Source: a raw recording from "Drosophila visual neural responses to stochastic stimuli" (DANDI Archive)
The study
The authors imaged neurons of the motion-detection circuit in the optic lobe of living fruit flies during visual stimulation. They altered ion channel expression in single cell types to ask how the timing of excitatory and inhibitory inputs to the direction-selective T4 and T5 cells relates to speed tuning.

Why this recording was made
It is one of many, from control flies and flies with altered channels; nobody chose it for what it shows. This female fly carries RNAi against the calcium channel cacophony in Tm3, an excitatory medulla input to T4. Tm3 neurons express the voltage indicator ArcLight, which dims slightly on depolarisation. Two-photon imaging (930 nm), one grey fluorescence panel. The clip runs 0 to 59.69 s: 195 frames, about 0.31 s apart, each averaging 4 of raw frames 1-780 (of 8498), taking the stated 13 Hz as correct. Averaging hides fast signals, and voltage changes may be too small to see. Stimuli during the clip are not stored; horizontal stripes or uniform flicker are probably stray stimulus light. Stored frames appear already motion-corrected, which can leave black margins and jumps; bleaching is uncorrected. Lightly smoothed, fixed contrast, enlarged 2x; scale not recorded, orientation uncertain.

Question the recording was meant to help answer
How does the voltage of Tm3 neurons vary over time during visual stimulation when cacophony is targeted by RNAi, compared with controls?

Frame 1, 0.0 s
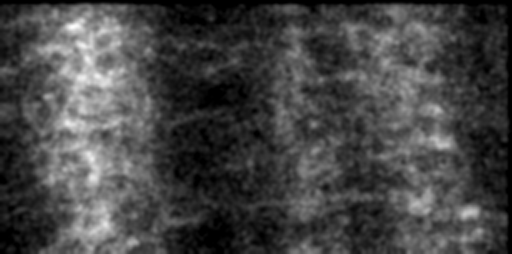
The Tm3 neurons here form repeating columnar units of the fly's ON motion pathway, with neurites arranged in layers across the medulla. A dense arbor band lies on one side, a dark gap crossed by a few thin processes follows, and two fainter bands lie beyond. This fits known Tm3 anatomy, with branches in outer layers around M1-M3 and M5 and terminals in M8-M10. The dense band is therefore probably the inner arbor near T4 dendrites, and the thin processes are probably axons crossing M6-M7, although orientation is uncertain. Rounded dark patches within the dense band are probably unlabelled neurites of other cell types.

In other work, Tm3 depolarises to brightening, driven largely through L1, and excites T4. Cacophony encodes the pore-forming subunit of a voltage-gated calcium channel best known for triggering transmitter release, but it may also shape the cell's own voltage. The experiment asks whether knockdown alters the size or timing of Tm3 responses.

ArcLight outlines arbors in all three bands, so the labelled cells look structurally intact. Its brightness here reflects membrane density and expression as well as voltage, so one averaged frame gives a baseline pattern, and cannot show whether Tm3 is depolarised or whether the knockdown worked.

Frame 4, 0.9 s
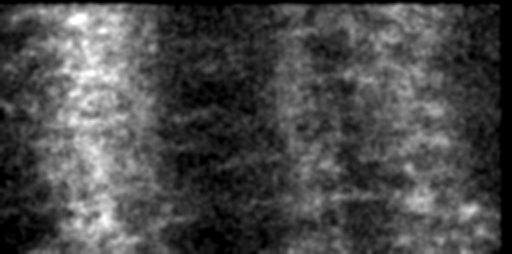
The Tm3 arbors show no voltage change that can be separated from movement over this first second. All three bands brighten, the dense arbor by about 9% and the two fainter ones by 4-6%. Brightening is the direction ArcLight takes on hyperpolarisation, but the fine texture of the first two frames also matches later frames poorly and the black margin widens quickly. The living brain was probably still shifting, so slightly different Tm3 branches entered the optical section.

A steady mean would not make the cells silent. In cultured cells ArcLight responds with time constants of about 10 and 50 ms (PMC3842285), so brief or opposing responses within each 0.3 s average would partly cancel.

One neurite crossing between the two fainter bands persists, while thin axons in the dark gap come and go from frame to frame, too quickly for neurites to grow or retract. Movement and photon noise near the detection limit both contribute.

The rounded dark patches in the dense band also blur, so my earlier reading of them as unlabelled neurites is less secure.

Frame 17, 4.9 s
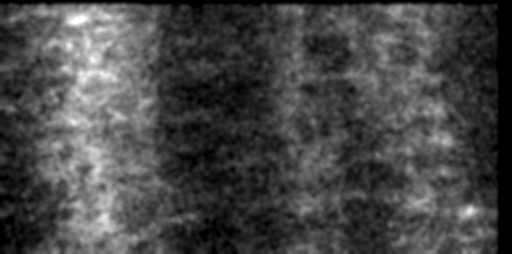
The Tm3 arbors in all three bands change brightness together. After about three steady seconds they brighten at 4.3 s and then dim by 4.9 s, by about 11% in the core of the dense, probably inner, arbor and about 15% in the two outer arbors. Dimming is the direction ArcLight takes on depolarisation, and Tm3 sends one electrical signal from outer to inner layers, so a simultaneous change in every layer is what a response shared by many Tm3 cells should look like. A single swing cannot settle it, because movement of the brain or stray stimulus light could also change every band at once. No single column stands out.

The labelled anatomy is stable. A bright varicosity-like spot in the dense arbor, another at the far outer edge, and a dark pocket between the two fainter bands all persist, so much the same Tm3 membrane remains in view. The pocket is probably unlabelled tissue around M4, where Tm3 branches little. Thin axons flicker in and out of the gap because so little labelled membrane leaves them near the noise.

Whether cacophony knockdown alters Tm3 responses remains untested here.

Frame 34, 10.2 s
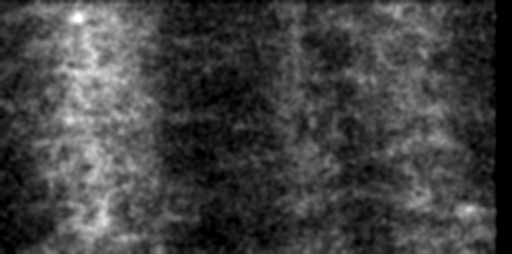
The Tm3 arbors now fluctuate rhythmically. All three bands brighten and dim together every two or three frames, about 5-6% either side of their mean, whereas steps before about 4 s were much smaller. The bands' frame-to-frame changes are almost perfectly correlated, as expected if many Tm3 cells depolarise and repolarise together to a full-field flicker, ArcLight dimming on each depolarisation. The dark gap fluctuates with a different timing, probably because a little stray stimulus light reaches the detector there, which suggests that a rhythmic stimulus is on. Such light would add the same amount everywhere, so it cannot explain swings that are far larger in bright arbors than in dark tissue. At about three frames a second the true rhythm may be faster than it looks.

Beneath it runs a slower fade, from about 4 to 10 s, of about 9% in the dense arbor and 13% in the outer ones. It could be bleaching, a focus shift or slow adaptation, and the changing image margin supports some movement. The bright spots and the dark pocket stay in place, so the Tm3 neurites have not rearranged.

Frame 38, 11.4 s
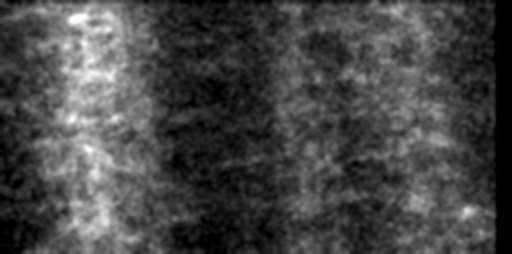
The Tm3 arbors continue their shared rhythm. The dense, probably inner, arbor brightens at 10.5 s, dims through 11.1 s and brightens again at 11.4 s, and both outer arbors follow frame by frame with similar fractional changes of roughly 10% between dim and bright. The fall and rise are therefore one more cycle of a field-wide fluctuation. In ArcLight terms the bright frames are the more hyperpolarised phase and the dim frames the more depolarised one, if the signal is voltage.

The core of the dense arbor gains brightness while the flank facing the gap changes much less. That difference matters, because a change in laser power or detector gain would scale the whole band equally. The flank may hold membrane, perhaps a different sublayer, where Tm3 voltage varies less, or more background. Focus is a weaker explanation, because the strands in the core keep about the same contrast at 11.1 and 11.4 s.

The slower fade has nearly levelled off. A cycle of this size cannot be used to judge bleaching, because a bright frame may be only the bright phase of the rhythm.

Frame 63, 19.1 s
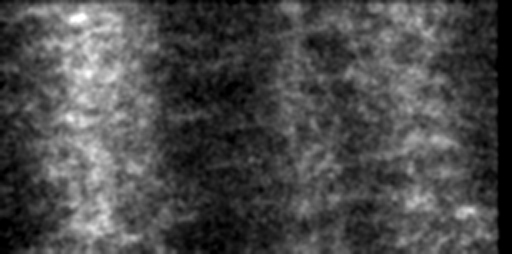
Tm3 keeps oscillating through these eight seconds. The dense, probably inner, arbor and both outer arbors rise and fall together about every 0.8 s as sampled, roughly 6% either side of their mean. The repeatability makes this far more secure than any single bright frame: chance noise and drift do not keep one rhythm for so many cycles in three separated layers.

Two signals can now be told apart. A small flicker adds the same amount in labelled and dark tissue and is probably stray stimulus light. A larger one scales with ArcLight brightness and is clearly out of step with it, so it is not the same light leaking into the arbors. Tm3 voltage following a full-field flicker is the most likely source, with depolarisation in the dim phase.

The outer arbors also recover by roughly 10% between 12 and 19 s while the dense arbor stays level. That slow, uneven change is more like drift of the section than voltage, and argues against fast bleaching. The bright spots, the dark pocket and a faint gap process, probably a Tm3 axon, all stay in place. The effect of the cacophony knockdown still needs a control given the same stimulus.

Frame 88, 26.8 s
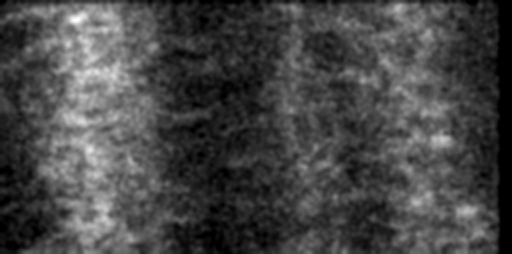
Tm3 carries on with the same shared rhythm. The dense, probably inner, arbor is bright at 21.5 and 25.5 s and dim at 20.3, 22.8 and 26.8 s, and both outer arbors reverse with it. Seen at spaced moments this looks like trendless wavering, but it is a regular oscillation sampled in different phases. The amplitude, about 6-8%, has not declined after some twenty seconds, so the arbors are not visibly adapting out of the response. Tm3 is known to respond to changes in brightness, and a repeating flicker would keep renewing that drive.

The dimming and brightening affect the core of the dense arbor much more than its flank facing the gap, as before. This pattern favours a signal from the ArcLight membrane over a change in gain, although voltage itself has no independent check here.

A thin process in the gap lines up with a recurring bright patch in the dense band. It is probably a Tm3 axon reaching its terminal branches, although the join is not resolved. It remains in place when frames are averaged, so its appearances and disappearances are photon noise. An intact axon reveals nothing about how well its terminals release transmitter after cacophony knockdown.

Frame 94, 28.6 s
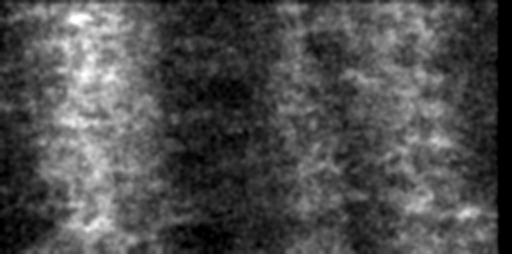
Tm3 passes through further cycles of its rhythm. All three arbors are bright at 27.1 s, dim at 27.4 s, bright at 28.0 s, dim at 28.3 s and bright at 28.6 s, with changes of about 10% between phases. If ArcLight is reporting voltage, the whole imaged population is repeatedly moving between a more depolarised and a more hyperpolarised state, the inner terminals with the outer branches. Delays shorter than a frame could not be seen at this sampling.

Two neighbouring spots that look brighter at 28.0 s, in the core of the dense, probably inner, arbor, do not need a local event. They coincide with a bright phase of the rhythm, and spots of this contrast are common in other frames, as photon noise on fixed branches would produce.

The process I took for an axon reaching its terminals looks faint at 28.6 s, while the bright patch beside it persists. The patch is real Tm3 membrane, but its link to that axon remains a guess. Another thin process recurs farther along the dense arbor's inner edge, consistent with several Tm3 axons crossing the gap near the detection limit.

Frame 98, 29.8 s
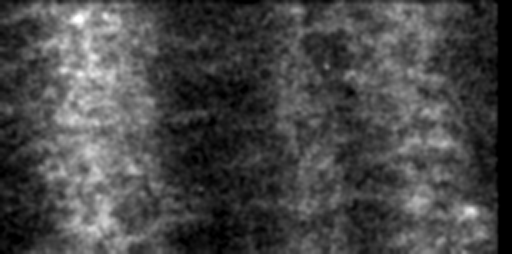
Tm3 completes another cycle or so of its rhythm in this second. The dense, probably inner, arbor and both outer arbors are bright at 28.6 s, dimmer at 28.9-29.2 s, bright at 29.5 s and dim at 29.8 s, with the last fall about 10% in every layer. Such a repeated swing, shared across layers, is what ArcLight should show if the Tm3 population depolarises together on each cycle of a full-field flicker. The apparent sharpening of strands in the dense arbor at 29.5 s is mostly this bright phase, because the strands' contrast relative to the arbor hardly changes.

The thin process in the gap beside the middle of the dense arbor stays at nearly the same place, roughly level with a bright strand in the arbor. Such persistence is hard to get from photon noise, so this is probably a Tm3 axon. Its connection to the terminals is still unresolved, and its presence says nothing about how cacophony knockdown affects Tm3 voltage.

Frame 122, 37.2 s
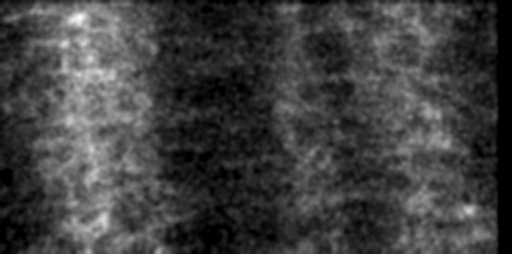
Tm3's shared rhythm continues until 36.6 s and then stops abruptly. By then it has run for about half a minute, with swings of roughly 6-7% either side of the mean in every layer and little sign of fading. Small tiles across all three arbors carry it, so it is not the work of one column. Such an abrupt stop suggests that a flickering stimulus ended, and bleaching, drift or noise would not end this way.

All three arbors then dim together to 13-17% below their preceding mean by 37.2 s. This direction fits a depolarisation as the stimulus changes, but the fine texture matches the earlier frames less well, so a movement of the brain may cause some or all of it. Bleaching would not remove this much within two frames.

Within the dense, probably inner, arbor, a short strand and a bright spot recur in nearly every frame, probably fixed Tm3 branches or varicosities. The probable axon in the gap again hovers near the noise. The persistent rhythm suggests that Tm3 still receives visual drive with cacophony targeted by RNAi. Whether that drive differs from normal cannot be judged without a control under the same stimulus.

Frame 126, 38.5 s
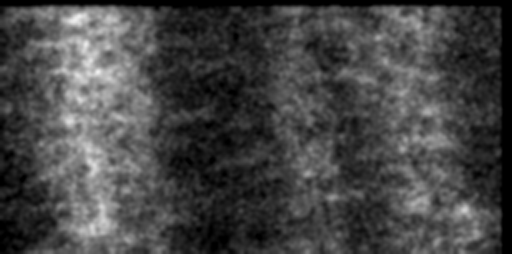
The Tm3 arbors regain brightness together, by about 10-19% from 37.2 to 38.5 s, but their rhythm does not resume. The absence of the rhythm suggests that the flickering drive is still off. ArcLight would brighten this way if Tm3 repolarised after the drop, yet the black margin widens from 38.2 s and the fine texture changes, so the brain moved over the same second. The two causes cannot be separated here. This quick return does exclude bleaching as the main cause of the drop.

Movement has an anatomical sign as well. A thin process running to the dense arbor's bright end spot, on the side away from the gap, stands out at 38.2-38.5 s more than just before, probably as it enters the optical section. A short neurite beside the dark pocket between the outer arbors is also clearer than usual at 37.8 s, but it is present at the same place in averages of earlier frames, so it is an existing Tm3 process, perhaps crossing M4. The short strand and bright spot in the dense arbor keep their places, so the branches have shifted slightly without rearranging.

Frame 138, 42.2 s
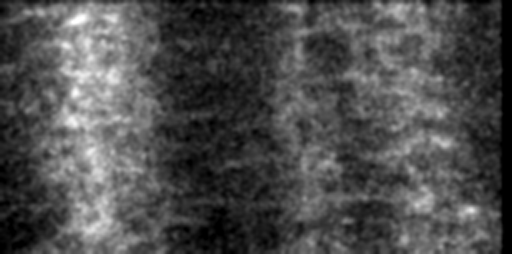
The Tm3 arbors are steady from frame to frame, with no return of the earlier rhythm, so there is no sign of a flickering drive. The outer arbors creep up by several per cent while the dense, probably inner, arbor stays level, an uneven change that suggests slow drift of the section. At 42.2 s all three brighten together by about 5-10%. ArcLight would brighten on hyperpolarisation, but one step without stimulus times is hard to interpret. I see no measurable sharpening of the strands or of the dark pocket in that frame, so refocusing is not shown either.

A thin process bridges the two outer arbors, well away from that pocket. It flickers with photon noise but keeps its place, and a faint line in the gap lies nearly level with it. Together they could be one Tm3 neurite running from the outer layers through M4 toward the inner arbor, the path known for this cell type, although the join within the intervening arbor is not resolved. Such a path would show intact wiring, not whether cacophony knockdown alters its signals.

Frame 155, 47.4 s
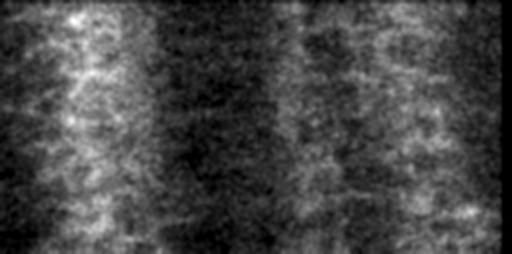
The Tm3 arbors brighten together to a peak at 43.4 s, stay high, and then fall together between 46.8 and 47.4 s, by about 12% in the core of the dense, probably inner, arbor and 9-13% in the outer ones. This is a slow change shared by all layers and unlike the earlier rhythm. Sustained hyperpolarisation followed by depolarisation would move ArcLight this way, perhaps under a different stimulus, but the fine texture has differed slightly from that seen before 37 s, so a slow movement of the brain remains an equal explanation.

Within the dense arbor a short beaded stretch looks clear at times and breaks up by 47.4 s, while the neighbouring varicosity-like spot stays bright. The break-up coincides with the general loss of light, so it is weak evidence for a local change.

The arbor's clumping is steadier. Bright clusters stay separated by the same darker clefts and may be terminals of neighbouring columns, although Tm3 arbors can spread beyond one column and no scale is available. The process bridging the outer arbors also keeps its place, supporting a real Tm3 neurite. The effect of cacophony knockdown is still untested.

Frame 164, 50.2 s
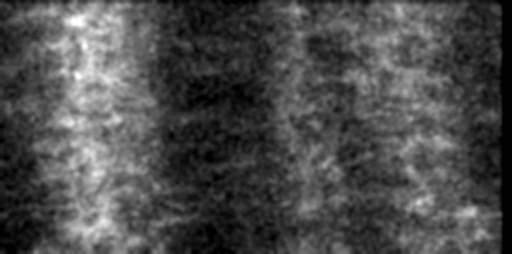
The Tm3 arbors rise and fall together over these three seconds: brighter at 48.6 s, about 8-12% dimmer by 49.2 s and bright again by 50.2 s, in the dense, probably inner, arbor and in both outer ones. A shared dip fits a depolarisation of many Tm3 cells as well as it fits a small movement, and one dip without stimulus times cannot decide between them. It does not repeat at the rate of the earlier rhythm.

The arbor's architecture is clearer. Two strands cross the dense band at fixed positions. The second includes the varicosity-like spot noted earlier, so that spot is probably a swelling on a crossing branch rather than an isolated one. At 49.2 s this strand extends toward the gap, where a faint process lies nearly level with it, perhaps its parent axon, though no join is resolved. Another gap process recurs at 48.0, 48.6, 49.8 and 50.2 s, probably a second Tm3 axon.

The neurite bridging the outer arbors becomes hard to see after 48.6 s, as expected near the noise. Stable branches leave the effect of cacophony knockdown untested.

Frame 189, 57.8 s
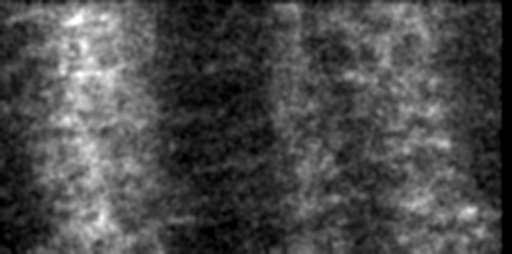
The Tm3 arbors brighten gradually together to about 56-56.6 s and then lose roughly 10% in every layer by 57.8 s. ArcLight would dim this way if many Tm3 cells depolarised, but the fine texture also matches earlier frames less well from about 57.5 s. Movement may therefore cause much of the loss, and the two cannot be separated. The earlier regular rhythm stays absent.

The anatomy adds one feature. A thin process on the side of the dense, probably inner, arbor away from the gap runs toward its bright end spot, clear at 52.6 s and again at 57.8 s. It was also visible in the first seconds and at 38.5 s, so it is an existing fibre that comes and goes with the section. If this arbor is the inner one, it could be a Tm3 axon leaving for the lobula, Tm3's known second target (PMC4496578), which my earlier notes left out. If the orientation is reversed, it could be a fibre to a cell body, so it does not settle which side is inner.

At 52.6 s a line also bridges the outer arbors, probably the Tm3 neurite seen before. The effect of cacophony knockdown remains untested.

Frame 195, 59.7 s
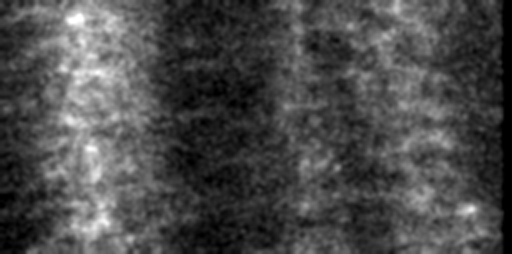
Tm3 ends the clip with small, slow changes and without its earlier rhythm. The core of the dense, probably inner, arbor brightens by about 6% to 58.8 s and then eases back by 59.7 s, while the outer arbors drift slightly down. Individual spots and strands look sharper in some frames than others, as photon noise on fixed varicosities would produce.

The two strands crossing this arbor persist. From 58.8 s a thin process in the gap recurs nearly level with the second strand, most clearly at 59.4 s. This fits the guess that it is the strand's parent Tm3 axon, though the join remains unresolved. The neurite bridging the outer arbors also returns at 58.2, 58.5 and 59.1 s, then fades into the noise.

Over the minute, Tm3's layered arbors stay in place and the mean ArcLight level ends near where it began. The main event was the rhythm from about 5 to 36.6 s, shared by all layers and probably a voltage response to flicker. Whether cacophony knockdown changes its size or timing would need stimulus times, unaveraged frames and control flies under the same stimulus.

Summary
Tm3 neurons carry brightening signals, driven largely through L1, from outer medulla layers to inner ones, where they excite T4. Here ArcLight outlines a dense, probably inner, arbor, a sparse gap probably corresponding to M6-M7, and two fainter, probably outer, arbors. All stay in place for the minute, so the labelled neurites have not visibly rearranged.

From about 5 to 36.6 s all three arbors brighten and dim together, about 6-7% either side of their mean, once every 0.79 s as sampled. The rhythm is nearly absent before 4 s and after 36.9 s, so it probably follows a flickering stimulus. Depolarisation dims ArcLight, and Tm3 voltage is the most likely cause. The swing scales with ArcLight brightness, while a small, out-of-step flicker adds equally to dark tissue and is probably stray light. A change in gain would not spare the dense arbor's gap-facing flank, which swings less than half as much as its core. Bright and dim frames have the same fine texture, which argues against movement.

Slower changes are less clear. All arbors fade from about 4 to 10 s, drop abruptly at 36.9-37.2 s, rise to 43.4 s and fall at 47.4 s. Slight texture or margin changes accompany several of these, so movement may contribute. The dense arbor ends near its starting brightness.

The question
The movie answers it only in part. It probably shows Tm3 voltage following a full-field flicker with cacophony targeted by RNAi, so visual drive to Tm3 is not abolished. That would fit a channel used mainly for transmitter release (PMC9352347), but knockdown strength is not measured here. The response's true size and timing cannot be read: averaging reduces it, and a flicker near 2 Hz would look the same at 3.25 frames per second. A slowpoke-RNAi fly recorded in the same part of its session shows nearly the same rhythm from about 4 to 36.6 s, with bright arbors and dark tissue nearly in opposite phase. This supports a shared stimulus. The control clips I could compare cover other parts of the session, so normal and knockdown responses cannot be compared. An answer needs unaveraged, stimulus-aligned traces from both genotypes.

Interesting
1. The shared rhythm (5-36.6 s) is strong in small patches of every arbor, but weak on the dense arbor's gap-facing flank. Perhaps Tm3 sublayers differ in voltage swing, or that flank holds more background. Confidence is high in the rhythm, moderate that it is voltage, low in the sublayer reading. Layer markers and faster imaging with known flicker would test it.

2. The arbors drop 13-17% just as the rhythm stops (36.9-37.2 s), then recover over about a second. This could be a depolarisation as the stimulus changes, or movement. Confidence in the drop is high, low in its cause; the slowpoke-RNAi fly shows no such drop. Repeats with a structural marker would decide.

3. Thin processes cross the gap, bridge the outer arbors and meet the dense arbor's end spot from the side away from the gap (0.0, 38.5, 42.2, 57.8 s). They could be Tm3 axons, the last bound for the lobula. Confidence is high that they are real, because they persist in averages, but low in their continuity and identity. Tracing single cells would decide.

